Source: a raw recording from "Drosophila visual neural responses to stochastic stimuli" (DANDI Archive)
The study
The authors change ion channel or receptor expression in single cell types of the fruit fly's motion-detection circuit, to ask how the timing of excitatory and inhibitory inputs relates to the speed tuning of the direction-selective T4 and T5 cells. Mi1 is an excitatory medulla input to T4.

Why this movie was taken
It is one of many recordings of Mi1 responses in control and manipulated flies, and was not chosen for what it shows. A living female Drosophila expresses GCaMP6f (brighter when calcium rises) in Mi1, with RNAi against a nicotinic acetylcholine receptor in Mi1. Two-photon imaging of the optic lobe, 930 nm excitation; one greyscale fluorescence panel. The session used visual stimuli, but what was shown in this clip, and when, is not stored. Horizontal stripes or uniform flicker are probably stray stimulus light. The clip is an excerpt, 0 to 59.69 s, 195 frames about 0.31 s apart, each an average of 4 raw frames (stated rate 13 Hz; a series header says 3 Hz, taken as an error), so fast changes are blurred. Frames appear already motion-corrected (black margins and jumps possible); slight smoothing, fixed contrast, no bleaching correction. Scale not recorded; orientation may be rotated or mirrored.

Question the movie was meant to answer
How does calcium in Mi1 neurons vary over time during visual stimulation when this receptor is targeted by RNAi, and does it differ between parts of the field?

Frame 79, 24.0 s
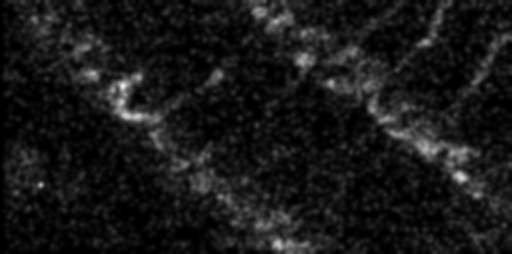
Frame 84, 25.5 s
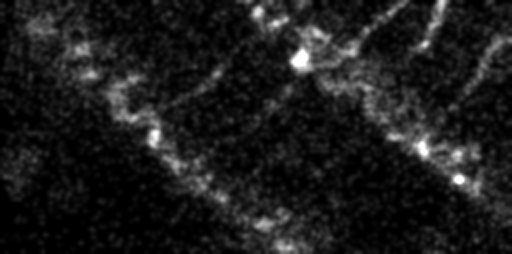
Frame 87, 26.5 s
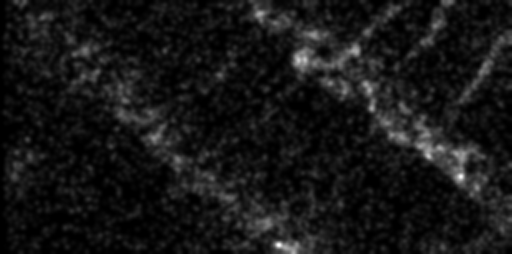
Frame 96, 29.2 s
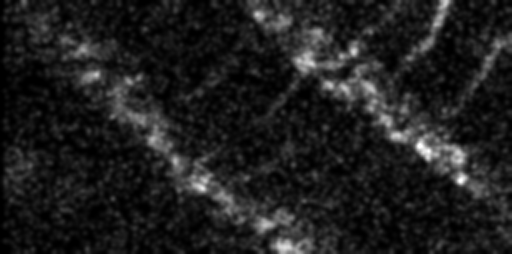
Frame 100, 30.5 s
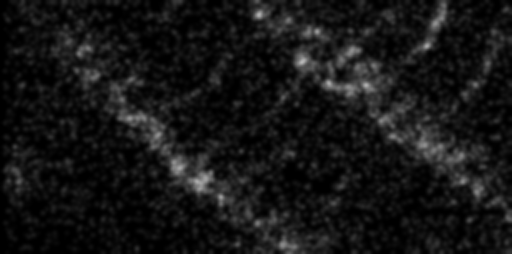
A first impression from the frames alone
Two neighbouring Mi1 cells, each probably traced through both layers, keep different calcium time courses. Seen: the hook, its gap neurite and the cluster that neurite approaches are bright together at 22.2 and 43.4 s, when the swelling is bright but, at 43.4 s, only moderate. The bouton right beside the hook instead brightens with the large swelling at 0.0, 8.3, 25.5, 32.3, 37.5 and 52.6 s, while the hook is not outstanding at 25.5 or 37.5 s. The neurite crossing from the swelling enters the distal band just past that bouton. Inference: the touching hook and bouton belong to two cells, each nearly uniform in calcium across layers, driven by different patches of light. This refines the notes, which left the swelling-bouton pairing open. If right, cell identity can be read from shared fluctuations in a densely labelled field.

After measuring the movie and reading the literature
Shared flicker separates two touching fly visual neurons
In one fly, two touching pieces of nerve cell in a crowded visual layer brighten at different moments and each best matches a different spot in a deeper layer, so they very probably belong to two separate cells, although the physical link was confirmed for only one of them.

Mi1 neurons each serve one column of the fly medulla and put out arbours at several depths (established knowledge). With all of them labelled, neighbouring arbours merge into a band. The first reader proposed that a hooked neurite and the bouton touching it belong to two cells, each traceable to its own spot in the deeper band.

Two limits come first. No sparse label, z-stack or stimulus record is available, and the neurite said to join the bouton to the swelling failed at both ends when tested against shifted traces.

The observation itself holds, for one pair in one fly. With common signal and movement removed, the hook follows its crossing neurite (0.69) and the deep top cluster (0.76) but not the touching bouton (0.12). The bouton follows the large swelling (0.56), which is unrelated to the hook (0.00). In 10 of the bouton's 11 events the swelling outdoes the top cluster; in 4 of the hook's 5 the reverse is true. Six of the eight named frames separate the groups by rank; 0.0 and 52.6 s do not.

Some measurements weaken it. Raw hook-bouton correlation is 0.56, and in frame-to-frame differences hook-bouton is 0.21 and hook-swelling 0.29 against 0.43-0.44 within groups. Slow changes therefore carry most of the separation. Further binning by 2 or 4 frames keeps or strengthens it; whether the 4-frame averaging hides fast shared signals cannot be tested without raw data. Smoothing and thick optical sections mix neighbours, so they would raise, not lower, the hook-bouton value. The excerpt is 60 s with two large hook events; without them the order remains (0.56 and 0.42 against 0.19). Motion is under 2 px.

Thus hook and bouton very probably lie in different cells (about 0.92). The hook, its neurite and top cluster form one cell across layers (about 0.93). That bouton and swelling are one cell is likely but not shown (about 0.7). Near-uniform calcium fits the hook cell only; different patches of light is untested.

As a general rule the idea is weaker. Of 14 traced neurites in five flies, 5 match at both ends, in three flies: two RNAi and one control. Another control gives 0 of 3 and the eagDN fly 0 of 2. The pairing therefore does not need the RNAi, but reading cell identity this way often fails in single planes.

The source paper could not be opened. Grouping pieces of one neuron by correlation is established, and Mi1 regions have been treated as separate cells. This is a tidy example of expected biology.

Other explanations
1. Bouton and swelling are neighbours sharing visual drive, not one cell. For: gapB is weak and fails the two-end test; post178 also follows the swelling (0.46) and correlates with p205 (0.54), so territories overlap. Against: the swelling is the bouton's best deep match, 10 of 11 events. About 0.25.
2. gapB belongs to a third cell: it lands near p205, but correlates with p205 at 0.08-0.12 versus 0.19-0.25 with the bouton and 0.17-0.23 with the swelling. Not excluded. About 0.25; overlaps with rival 1.
3. One cell with local compartments, hook and bouton differing inside it. Against: hook matches a spot about 140 px away through a visible neurite while failing to match the touching bouton. About 0.05.
4. The pattern is made by removing the shared signal. Regression can push unrelated traces apart (hook-swelling goes to -0.24 with an all-band regressor). Against: the order is the same in raw data (0.88, 0.78 versus 0.56, 0.49). About 0.03.
5. Motion, focus or stray light: regressed out; maps follow neurites in this movie, though dim seeds elsewhere show row artefacts. About 0.01 for the hook group.

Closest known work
Nearest: PMC12121936 (opened), which groups separated regions of one neuron by high activity correlation (mouse axons, threshold r = 0.8). Same logic; different cell and species.
PMC6823504 (opened passages): Mi1 imaged at about 13 Hz with regions assigned to different cells; voltage and glutamate indicators, no cross-layer tracing in the passages read.
PMC13211874 (opened passages): GCaMP6f in Mi1 with manual regions; C2/C3 compared across layers; no touching-cell assignment seen.
PMC5435463 (opened passages): EM connectome of T4 inputs; anatomy only.
PMC7515906 (opened passages): layer and cartridge responses, pan-neuronal label.
PMC6079023 (opened passages): Mi1 calcium in one region over layers 8-10.
Recalled, not read: comparison of Mi1 voltage and calcium by layer (id tried in a check unavailable).
Left as new: only this example in Mi1, where contact and nearness would assign the bouton to the other cell.

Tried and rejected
Factorisation into 14 components: one shows hook, neurite and top cluster with little else; those containing bouton and swelling also contain other parts of both bands, so it supports the first group only (a first run failed on a library option). The strongest blind cross-band pair in the main movie, (329,84)-(201,185) at 0.58, has no neurite that I traced, so a high correlation alone does not prove one cell. Hook residual autocorrelation near 10 s (0.41) and 21 s (0.33) might be a repeated stimulus; not pursued. An RNAi effect on cross-layer match was not tested: the two controls disagree.

